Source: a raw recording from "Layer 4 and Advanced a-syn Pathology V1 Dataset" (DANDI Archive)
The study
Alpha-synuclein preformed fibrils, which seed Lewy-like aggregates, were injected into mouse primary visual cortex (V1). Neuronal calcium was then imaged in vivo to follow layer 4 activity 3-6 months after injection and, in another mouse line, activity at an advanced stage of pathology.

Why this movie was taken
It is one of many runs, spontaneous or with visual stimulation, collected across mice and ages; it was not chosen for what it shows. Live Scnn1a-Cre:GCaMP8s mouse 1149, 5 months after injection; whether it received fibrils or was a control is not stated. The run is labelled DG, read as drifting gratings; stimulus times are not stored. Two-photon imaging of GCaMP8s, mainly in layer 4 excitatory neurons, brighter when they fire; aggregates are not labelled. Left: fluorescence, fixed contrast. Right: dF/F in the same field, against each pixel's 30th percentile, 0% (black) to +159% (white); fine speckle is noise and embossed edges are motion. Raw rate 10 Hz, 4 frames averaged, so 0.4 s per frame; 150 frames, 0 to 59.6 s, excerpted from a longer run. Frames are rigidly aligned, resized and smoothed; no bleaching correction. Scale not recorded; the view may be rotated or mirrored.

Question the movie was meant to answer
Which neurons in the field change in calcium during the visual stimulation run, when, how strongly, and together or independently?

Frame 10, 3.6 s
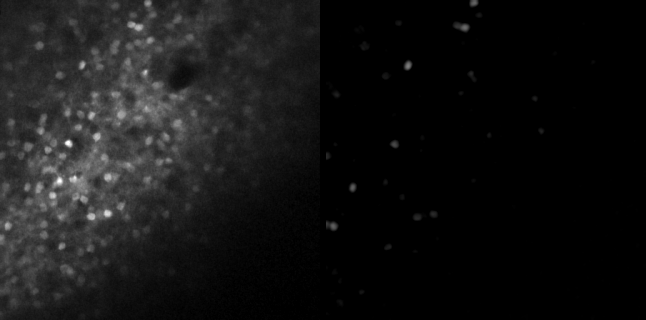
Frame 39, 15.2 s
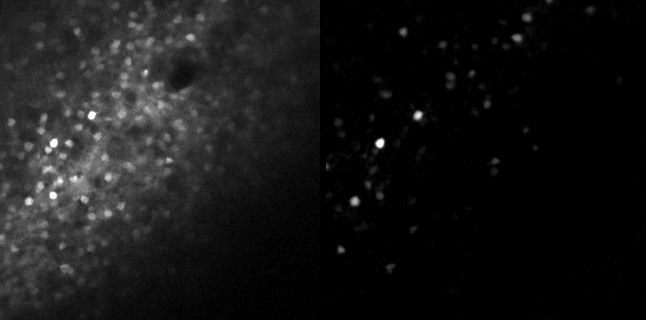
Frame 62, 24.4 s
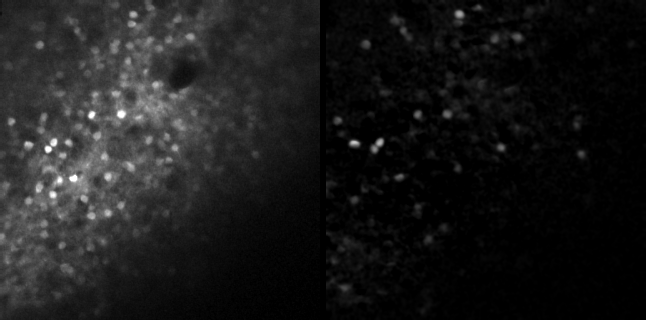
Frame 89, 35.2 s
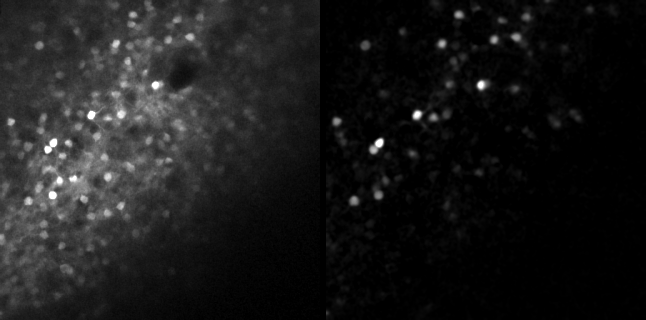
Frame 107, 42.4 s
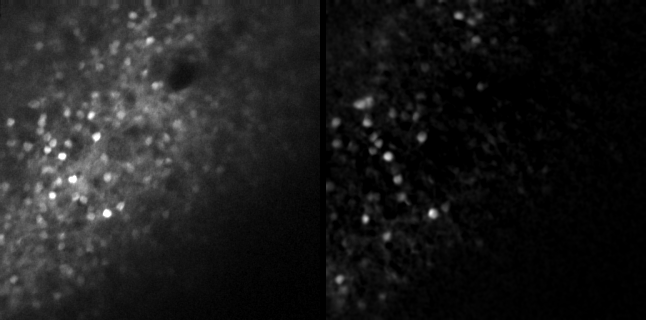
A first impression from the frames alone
One layer 4 neuron holds a plateau for about 30 s with step-like onset and offset, across many 4 s cycles. Seen: the kymograph shows this soma jump from baseline to near the display maximum around 9.2-9.6 s. It stays there through neuropil rises and troughs alike, dips once near 25 s, and collapses around 39 s. At 11.6, 28.8 and 32.0 s it stays very bright while most of the field is dark. Established: GCaMP8s decays far faster than this, and a grating-tuned cell should follow stimulus changes. Inference: it could be firing persistently, sitting in a bistable or disinhibited state, handling calcium poorly, or spending an epoch inside the imaging plane. Saturation hides any modulation at the top.

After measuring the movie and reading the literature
A neuron's 30-second "plateau" is not flat
One visual-cortex neuron really stays bright for about 30 seconds, but its flat top comes from the display limit: underneath, its signal goes up and down, and 15 of 96 active neurons (this one among a few that stay bright throughout) brighten and fade at the same two moments.

What cannot be tested comes first: without stimulus times, behaviour, treatment or unsaturated traces, the cause stays open.

The first reader saw one layer 4 neuron jump to a plateau at about 9.4 s, hold for 30 s and collapse near 39 s. The long elevation is real in that one soma: dF/F climbs from 0.02 to 1.35 over frames 22-25 and stays above half maximum until 42 s, dipping at 25.2 s. The offset is a fall over about 6 s, not a step.

It is not a cell entering the plane. It is already visible as a ring with a dark nucleus and fills in place; quiet structure matches across blocks about as well as within them.

The plateau is not flat. Core pixels are clipped in 74 of 150 frames. An unclipped rim varies roughly between dF/F 0.7 and 2.6 and follows the neuropil (r=0.65), unchanged after removing image shifts. It never reaches baseline: 239 at lowest against 136 when off. The evidence against strong stimulus-locking is that the 4 s component is only 10% of plateau height. Fixed display contrast produced the flat top; averaging and excerpting could not have produced the elevation.

Both edges belong to the field. Of 96 active cells, 22 rise at 9.6 s, 34 fall at 39-40 s, and 15 do both, against at most 5 in 1,000 shuffles; the switch remains when only 65 never-clipped cells are used. But the group does not hold a 30 s state: of 34 cells raised in the block, only 2 (by occupancy A and (91,115)) stay above half for 90% of it, and the median is 43%. So the shared element is the switching; the unbroken elevation is rare.

Across other movies, a 30 s plateau appears in 0 of 5. Population switches beyond chance appear in 3 of 5, including both spontaneous runs and a second mouse, and not in two grating runs with only 18 and 23 active cells. That leans towards an internal slow state over a held grating condition, but this is inference. No disease reading is justified.

No source paper was found; the record does not mention this (searches 12, 15, 25, 30). The nearest paper opened describes V1 layer 2/3 ensembles with activated and inactivated cells lasting about 1.6 s. What is left as new is duration, in two cells of one movie. Overall this is a real but modest event whose striking flatness is a display effect; the switching is the part worth aligning with stimulus and behaviour logs.

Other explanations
1. Soma moves into the imaging plane: under 5%. Against: at baseline it is a ring with a dark nucleus and fills in place; low-variance structure correlates 0.98-0.99 between blocks, within-block controls 0.98-0.99; at least 99% of 131 ROIs visible in every block; residual shift at most 0.55 px. For: all-pixel correlation between blocks is lower (0.93-0.97) than within most blocks (0.97-0.99), as activity changes would also give; many cells exchange at the same two times.

2. Ordinary separate transients hidden by the display ceiling: about 10%. Against: the rim never returns to baseline (minimum 239 vs 136, SD about 13). For: the top is clipped, the rim dips to 37%, and the median block cell is up only 43% of the time, so for most cells (not A) transients are the better description.

3. Cell-autonomous bistable firing: about 7%. Against: cell (91,115) has nearly the same time course (r=0.96, itself 70% clipped), and both edges coincide with population switches. For: A and (91,115) are unusual, 2 of 34, in staying up throughout.

4. Fibril-related calcium mishandling: about 5%, untestable. Against: it dims within seconds, and switching also occurs in mouse 1087, whose treatment is also unknown.

5. Neuropil contamination or motion as the source of the elevation: under 2%.

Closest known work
NEAREST, PMC11015011 (passages opened): mouse V1 layer 2/3 ensembles during gratings, with activated and inactivated cells. Same: groups of V1 cells switch together. Differs: layer 2/3, about 2 s stimuli; continuous evoked activity 0.78 s in single neurons and 1.61 s in ensembles. It quotes calcium decay constants near 5.8 s for spontaneous transients, so slow falls are not unusual there. Left as new: only the duration, about 30 s in 2 layer 4 cells, and co-switching in 15 of 96.

PMC8643497 (opened in part): striatal fibrils, awake somatosensory cortex, GCaMP6s. Same: fibril model, two-photon calcium, more frequent and larger transients. Differs: region, sensor, age; no plateau report in the passages seen.

PMC10060165 (passages opened): jGCaMP8s is the slow-decay, most sensitive jGCaMP8 variant and saturates at fewer spikes than jGCaMP7. No 30 s plateau in the passages read.

PMC8376248 (abstract only): V1 ensembles stable for weeks. PMC6971207 (abstract only): layer 4 calcium imaging with repeated gratings, about plasticity.

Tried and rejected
A 5-7 px rim proxy for A failed (r=0.08), as did a full ring and a one-pixel version, because a neighbour lighting at 42-47 s contaminates them. The claim that the other cells hold the plateau with A was rejected: 2 of 34 do at 90% occupancy. Mutual exclusion is not claimed: 22 lowered cells against a null maximum of 27. The claim that switching is specific to this mouse or to gratings was rejected: 1087 spontaneous and 1149 spontaneous also show it. Recurrence about every 50 s was not supported: correlation with the block pattern rises only from -0.78 to -0.19 at the end. Depth change was tested and rejected. In 1149 spontaneous, static structure drifts more (0.978 to 0.957 with lag), so its runs and switch are weaker evidence.

Processing: clipping by the fixed display contrast produced the flat top. Averaging four frames (0.4 s) cannot make a 30 s elevation but hides fast transients and limits onset timing. The excerpt contains both edges, so excerpting did not truncate the event. The 30th-percentile dF/F baseline scales amplitude only; the left panel shows the event without it.

